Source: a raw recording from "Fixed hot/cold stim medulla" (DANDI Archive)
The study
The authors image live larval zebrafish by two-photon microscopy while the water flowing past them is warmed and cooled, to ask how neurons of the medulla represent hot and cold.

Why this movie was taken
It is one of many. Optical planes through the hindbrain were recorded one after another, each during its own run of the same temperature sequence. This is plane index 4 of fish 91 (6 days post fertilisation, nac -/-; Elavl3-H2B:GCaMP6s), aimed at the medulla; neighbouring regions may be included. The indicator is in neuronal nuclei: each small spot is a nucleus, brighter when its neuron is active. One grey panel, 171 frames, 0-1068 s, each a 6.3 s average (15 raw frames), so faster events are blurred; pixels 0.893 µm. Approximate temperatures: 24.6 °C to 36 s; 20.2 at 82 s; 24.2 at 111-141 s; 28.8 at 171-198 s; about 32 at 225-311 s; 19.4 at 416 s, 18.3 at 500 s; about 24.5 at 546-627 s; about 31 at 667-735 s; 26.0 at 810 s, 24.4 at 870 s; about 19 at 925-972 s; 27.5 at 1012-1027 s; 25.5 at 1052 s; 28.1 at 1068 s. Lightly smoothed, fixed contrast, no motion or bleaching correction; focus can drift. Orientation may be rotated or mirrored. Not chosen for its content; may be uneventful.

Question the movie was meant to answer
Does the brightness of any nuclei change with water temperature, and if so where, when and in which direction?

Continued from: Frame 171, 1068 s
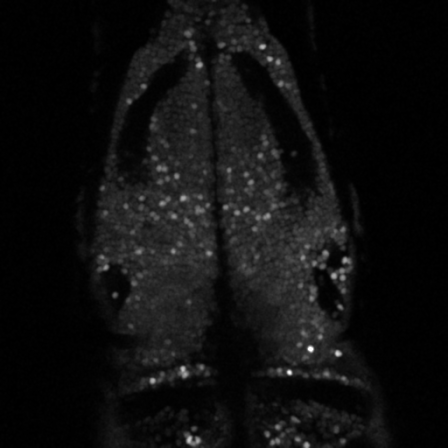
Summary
Skin thermosensors probably feed hindbrain circuits that split temperature by direction, as known from other larval zebrafish work; here nuclear calcium reports the outcome. Cooling recruited rostral lateral groups, possibly cerebellar granule cells or their neighbours, at 44-75, 346-416, 779-804 and 873-930 s, and weakly at 1043-1049 s. In the three longer coolings to about 20 °C or below, paramedian, neuropil-edge or caudal neurons joined later. The lateral groups stayed partly active through long cold, then fell sharply on rewarming (503-521 and 974-986 s), as expected from cooling-rate sensitivity plus a sustained cold drive. Warming engaged a more caudal bilateral medullary population, most strongly at 151-163 and 647-653 s and more briefly or laterally at 113, 515-547 and 993-999 s; warming from 28.8 to 32 °C added little. A sparse set persisted through heat. Neurons at the caudal outer margins brightened as cooling from heat began (327, 760 s), and also at 999 s in rewarming. Nuclei smeared by movement appeared during warming or in heat, and once at 603 s in steady 24.6 °C water just before a medullary burst, but not in cold, so swimming or arousal contributes. Many neuropil-edge neurons stayed active throughout, some with a cold-sensitive component. Focal shifts, often following temperature, repeatedly changed which cells were sampled.

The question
Partly answered. At the population level, yes: rostral lateral neurons on both sides brighten with cooling and dim with rewarming, repeatedly and in nearly steady planes (339-364, 503-521, 880-905, 974-986 s). The 364 s frame shows them active; at 264 s, in heat at a similar depth, they are mostly dim. The same pattern recurs in a neighbouring plane of this fish, and a second fish has lateral groups that brighten in cold and fall on rewarming, although some also light in heat there. Medullary neurons caudal to them brighten with warming, most convincingly at 151 s, which matches quiet 25 s, and at 515-521 and 993-999 s, where planes match. Sustained heat coding is less certain, because tonic activity, arousal and focus remain alternatives. Cold-suppressed cells are only candidates. No motion-corrected per-nucleus traces or behavioural record are available here.

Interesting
1. Cold neurons fell silent while the water was probably still about 21-22 °C, colder than when they first lit. Rewarming may inhibit them or remove sensory excitation. I am fairly confident of the fall, less of the cause. Ramps with different speeds and holds, with inhibition blocked or sensory axons imaged, would test this.

2. Cold activity began laterally and reached medial and caudal neurons about 25 s later in three coolings; in a neighbouring plane the lag was about 25-50 s. This could reflect relay or colder thresholds. The order is moderately secure, and the stronger side may only reflect a tilted plane. Slow temperature staircases and ablation of the lateral groups would separate the explanations.

3. Medullary bursts stopped at the same rostral border in warming and, more weakly, in steady heat (289, 691 s). They may mark a premotor territory whose use warming and heat make more likely. Movement smeared several of them, but nuclei were sharp at 113, 157 and 999 s, so visible movement need not accompany the activity. This is tentative. Simultaneous tail or motor-nerve recording, including in paralysed fish, would test it.

